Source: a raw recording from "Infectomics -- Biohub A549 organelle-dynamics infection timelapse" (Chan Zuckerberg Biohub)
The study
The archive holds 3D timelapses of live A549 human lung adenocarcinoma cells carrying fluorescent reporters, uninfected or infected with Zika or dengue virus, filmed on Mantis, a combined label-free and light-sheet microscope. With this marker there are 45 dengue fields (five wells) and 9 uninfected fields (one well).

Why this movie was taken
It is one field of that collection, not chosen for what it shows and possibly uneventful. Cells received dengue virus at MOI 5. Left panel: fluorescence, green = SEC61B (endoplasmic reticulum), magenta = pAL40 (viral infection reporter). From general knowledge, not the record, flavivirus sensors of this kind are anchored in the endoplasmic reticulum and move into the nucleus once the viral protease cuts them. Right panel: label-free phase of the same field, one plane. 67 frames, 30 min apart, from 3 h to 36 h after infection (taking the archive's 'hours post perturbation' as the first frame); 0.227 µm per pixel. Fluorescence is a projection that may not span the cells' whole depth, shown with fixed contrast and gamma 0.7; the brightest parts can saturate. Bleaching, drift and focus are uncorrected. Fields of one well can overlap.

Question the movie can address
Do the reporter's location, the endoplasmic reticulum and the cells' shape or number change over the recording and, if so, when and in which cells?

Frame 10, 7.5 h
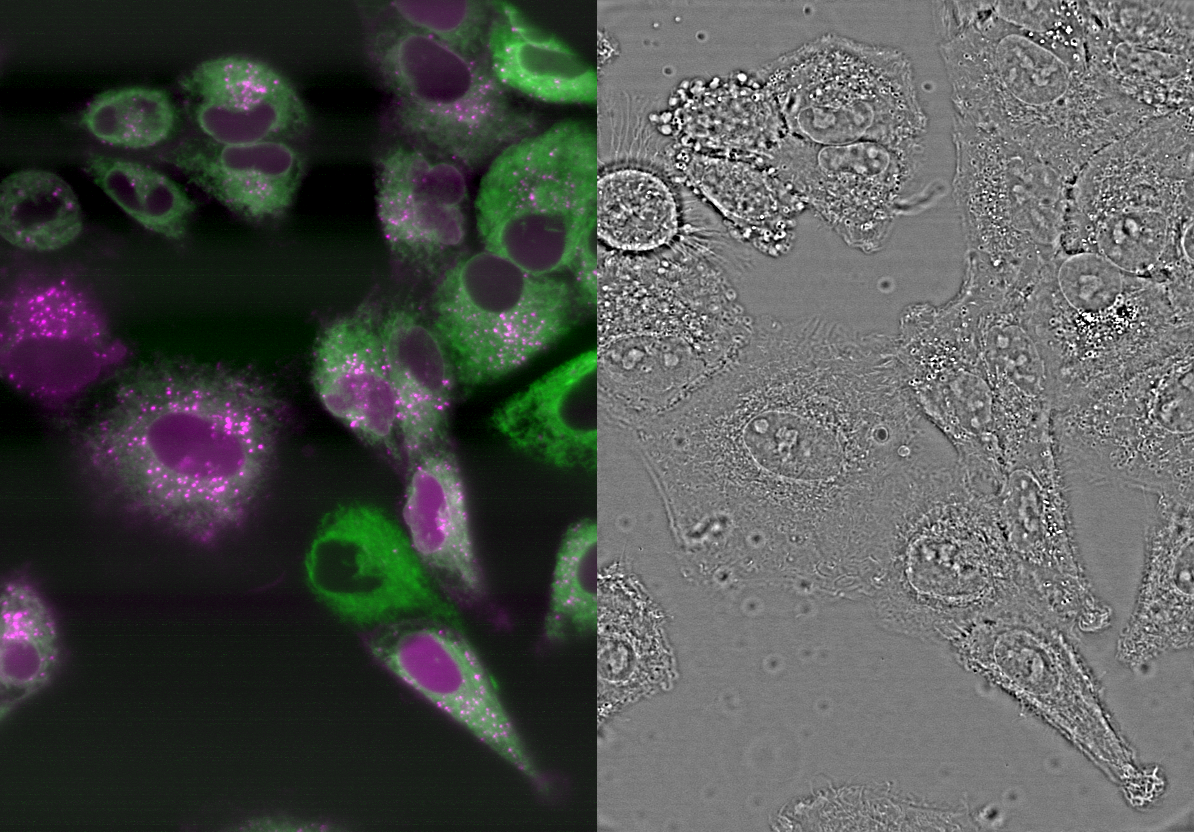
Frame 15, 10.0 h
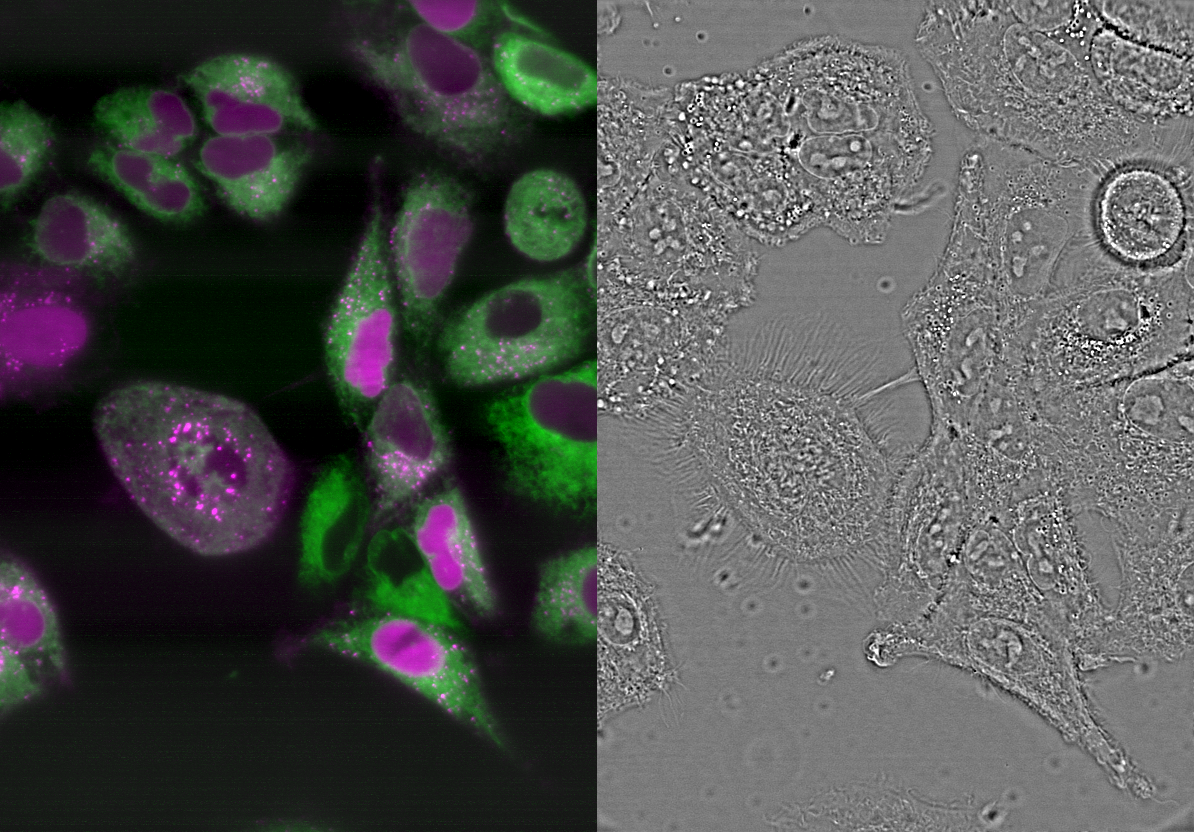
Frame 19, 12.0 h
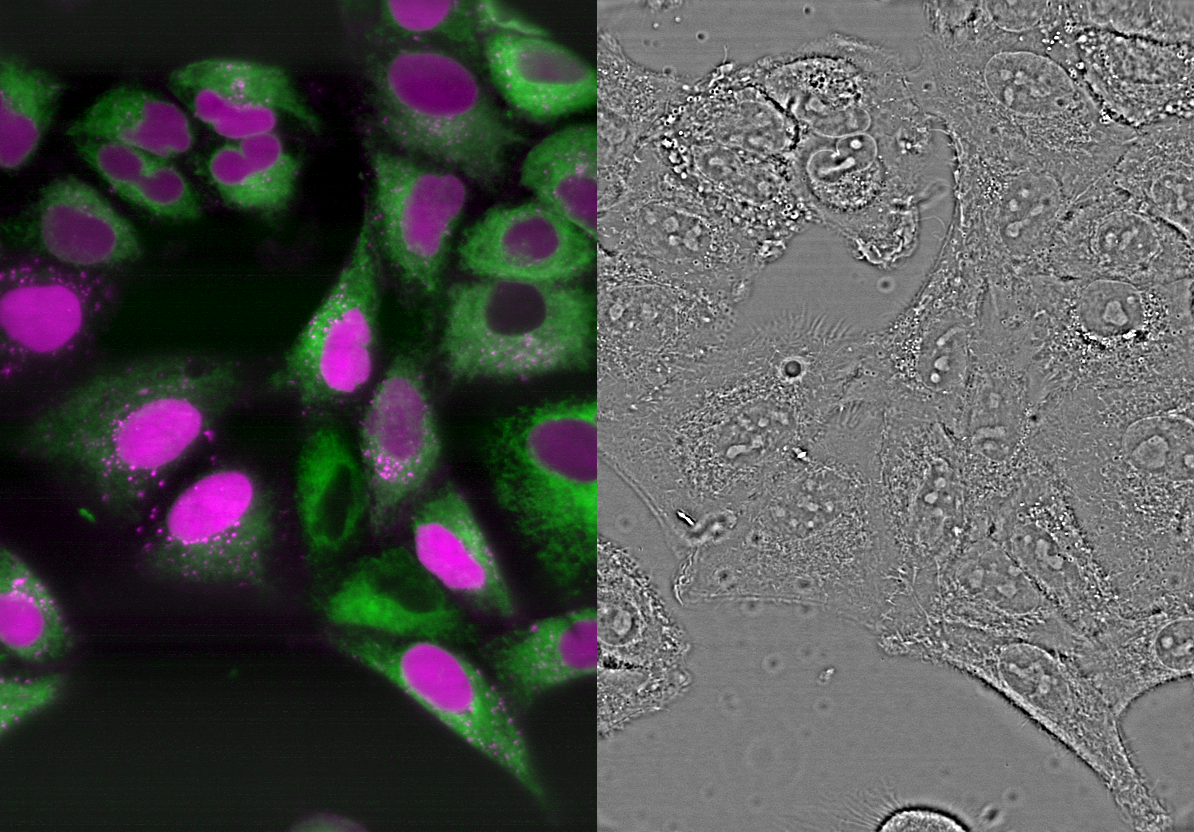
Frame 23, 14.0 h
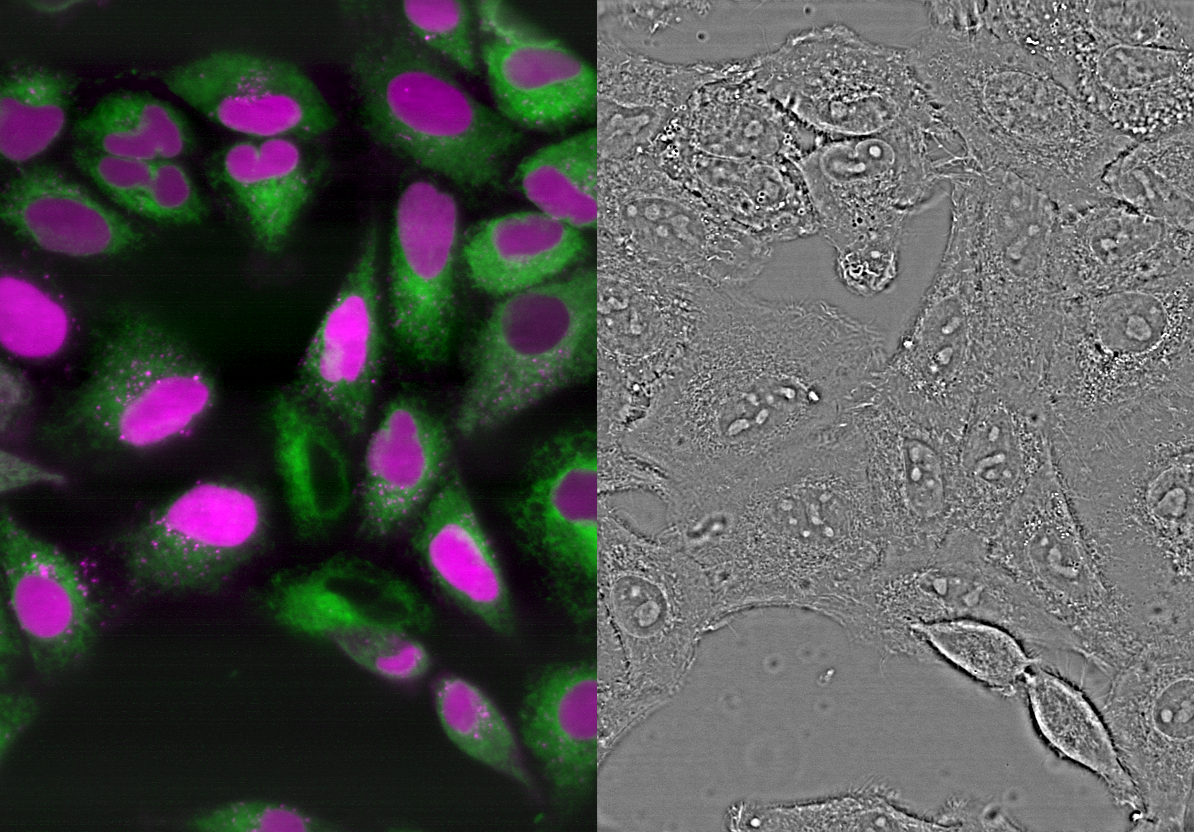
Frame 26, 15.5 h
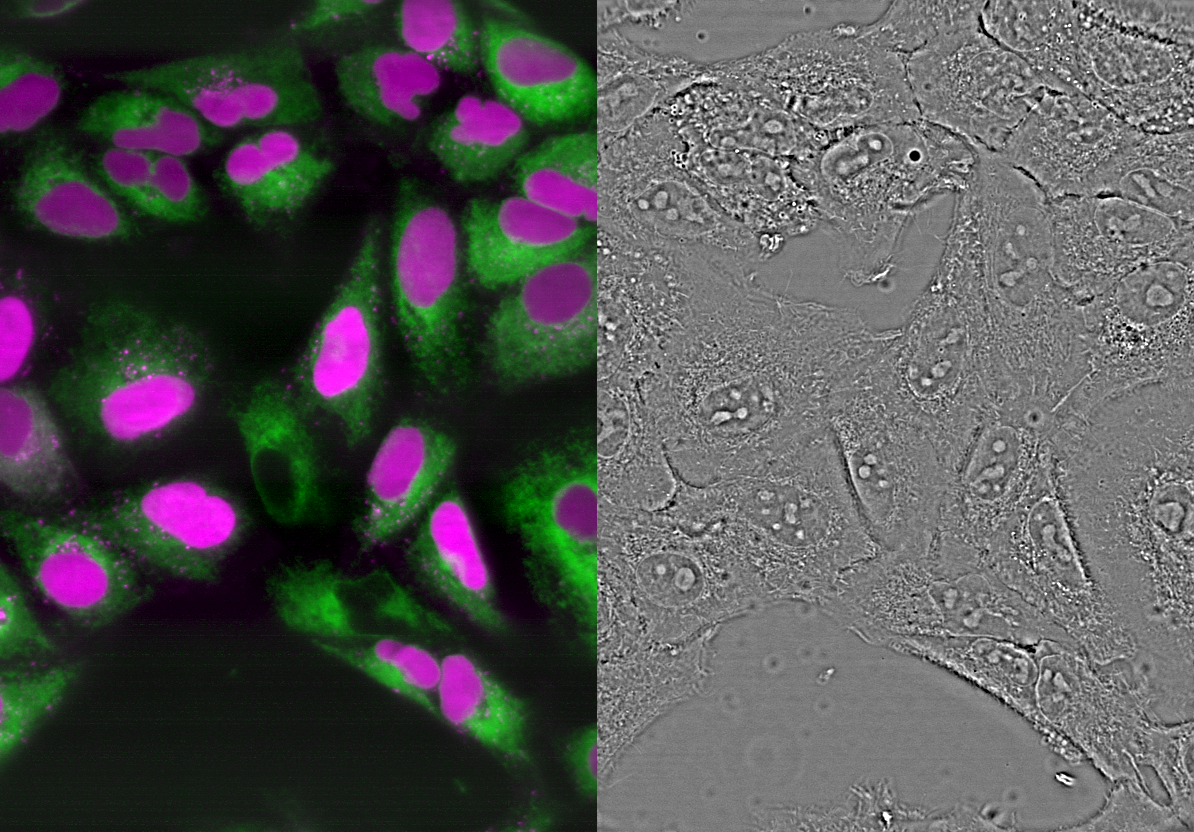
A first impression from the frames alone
Nuclear reporter disperses at mitosis and refills within about 30 min, but the daughters look brighter together than the mother did. Frames: the mother's nucleus is full at 9.5 h, reporter spreads through the cell at 10-10.5 h, and by 11 h both daughter nuclei look at least as intense as hers, then brighter by 12 h; puncta stay outside. Inference: rapid re-import of already cut fragment explains the refilling, but if the summed daughter signal truly exceeds the mother's, new cleavage or release from ER and puncta must add to it around division. Simple re-import predicts conservation. The same cycle recurs in other cells, so daughters can look newly positive only because their mother was.

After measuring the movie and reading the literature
Reporter refills daughter nuclei; extra gain unproven
When a dengue-infected cell divides, its glowing nuclear infection marker spills out and soon reappears in both daughter nuclei, which look brighter than the mother mainly because the marker was already rising and probably because new nuclei are small, although a modest extra gain at division cannot be excluded.

The decisive test, total reporter in the raw 3D volume, could not be run, and the substitute control comparison came out mixed. What follows separates what is seen from what is not settled.

Seen: the central cell's nucleus is full at 9.5 h; at 10 h reporter spreads through the cell; at 10.5 h two rounded daughters are diffuse; at 11 h both nuclei are full while puncta remain outside. Dispersal and refilling occur in all 14 dengue divisions measured, in three fields. Re-import of an already cut fragment is the natural inference, not a tested mechanism.

The daughters are brighter: 0.637 and 0.789 against 0.438, and summed nuclear signal rises 1.56-fold. Across events, daughter concentration exceeds the mother's in 12 of 14. But the mother was already climbing, and both measured undivided neighbours rose 1.58- and 1.28-fold in the same frames. Against her own trend the daughters exceed expectation by 18%, falling to 7% within an hour. Over all 14 the trend ratio has median 1.03, range 0.77-1.38. In a late division on the reporter plateau, concentration is unchanged and summed signal is 1.10-fold. Ongoing accumulation therefore explains much of the effect.

It does not clearly explain all of it. In 11 divisions with at least three matched undivided nuclei, trend-corrected concentration exceeds the control upper quartile in 6, where about three are expected, and summed projected signal in 9. Scaling by nuclear shape leaves 3 of 11, with 8 above the median. That scaling assumes equal nuclear shapes, so it shows only that smaller nuclei could account for the excess. In the target cell the scaled amount is 1.12-fold at first but 1.66-fold an hour later.

The projection could produce part of the result. Reporter and ER marker both appear to lose 40% or more of their signal in rounded cells and regain it; target whole-cell signal then ends above the mother's (x1.34-1.50), which I cannot interpret. In an uninfected field, three divisions left nuclei dim (0.045-0.086), although four of six daughters rose slightly. That small rise cannot match the target's, but suggests a shape or projection contribution.

Bright daughters thus largely inherit an already cut pool, a practical point for scoring infection onset. FlavER, the nearest opened paper, reports the rising nuclear signal; the passages I retrieved do not discuss dividing cells. No paper accompanies the record. A modest division-linked gain remains possible, at about 20%.

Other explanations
1. A division-linked gain (release from ER/puncta, or extra cleavage). FOR: concentration above the controls' upper quartile in 6 of 11 (about 3 expected), with A3 frames 19 and 21 and B3 frame 30 at 1.38, 1.29, 1.32 of trend; A3 frame 19 held cytoplasmic reporter. AGAINST: shape-scaled amount above the upper quartile in only 3 of 11; A3 frame 37 falls to 0.77, main frames 23 and 56 are 0.94 and 0.98. About 20%. Its cause is untested.
2. Pure projection/shape effect. FOR: apparent 40-67% loss and recovery in mitosis in both colours; summed signal is inflated when two small nuclei replace one; small rises in 4 of 6 uninfected daughters. AGAINST: mother and undivided neighbours rise too. About 12% alone; contributes anyway.
3. Re-import with no accumulation at all. AGAINST for the target cell: mother and neighbours rising. Fits the late division. About 2%.
4. Mitosis makes nuclei positive without virus. Uninfected mothers 0.033-0.073; daughters 0.045-0.086, i.e. U1 0.033 -> 0.058/0.062, U2 0.073 -> 0.060/0.060, U3 0.036 -> 0.086/0.045. The rise is at most 0.05, against 0.2-0.35 in the target cell. About 1%.

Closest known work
Nearest opened: PMC9640912 (FlavER; passages only): ER-anchored, protease-released fluorescent protein with NLS in DENV-infected U2OS cells; nuclear signal starts about 8 h and rises, absent in mock. Same: principle and rise. Differs: U2OS, reporter/ER ratio per cell; passages returned for division/mitosis/daughter terms do not discuss dividing cells. Its Figure 7 caption describes the time course, not division. Left as new: quantified behaviour of such a reporter through 14 divisions, in a different cell line.
PMC12336820 (passages): same reporter family and kinetics; returned passages do not treat mitosis.
PMC11203561 (passages): ER-to-nucleus SARS-CoV-2 PLpro sensor; division mentioned only for plasmid entry.
PMC7289584 (not opened; abstract opening only): envelope breakdown and reassembly in mitosis.
PMC13761373 (not opened; abstract opening only): NLS-GFP time-lapse of nuclear rupture, not mitotic accounting.

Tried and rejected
Whole-cell integration as a conservation test was rejected: both colours apparently vanish and return in mitosis, and the polygons in a check clip or include other cells. There, for the record, late-division magenta is 2308 -> 2306 (upper daughter clipped) and A3 frame 19 -> 21 is 4025 -> 5168 (5174 at frame 16, neighbour included). Automatic tracking merged puncta in the target cell, so it was measured by hand and has only two hand-picked controls. Three candidates were dropped after viewing: a non-dividing multinucleate cell in main, a dying cell in B3, an edge division in A3. The main division at 13.5-14 h was left out because daughter contours fragmented then merged; the left-edge division at 17 h because the mother is cut off and daughters saturate. Three events lack reliable controls: A3 frame 15 (n=1), B3 frame 17 (n=2), and B3 frame 18 (n=3, unstable extrapolation). The first tracking script returned nothing. The choice of 1.5 h after the last maternal frame affects the ratio: several nuclei are not yet refilled at 1 h (A3 frame 29 is 0.65 of the mother).

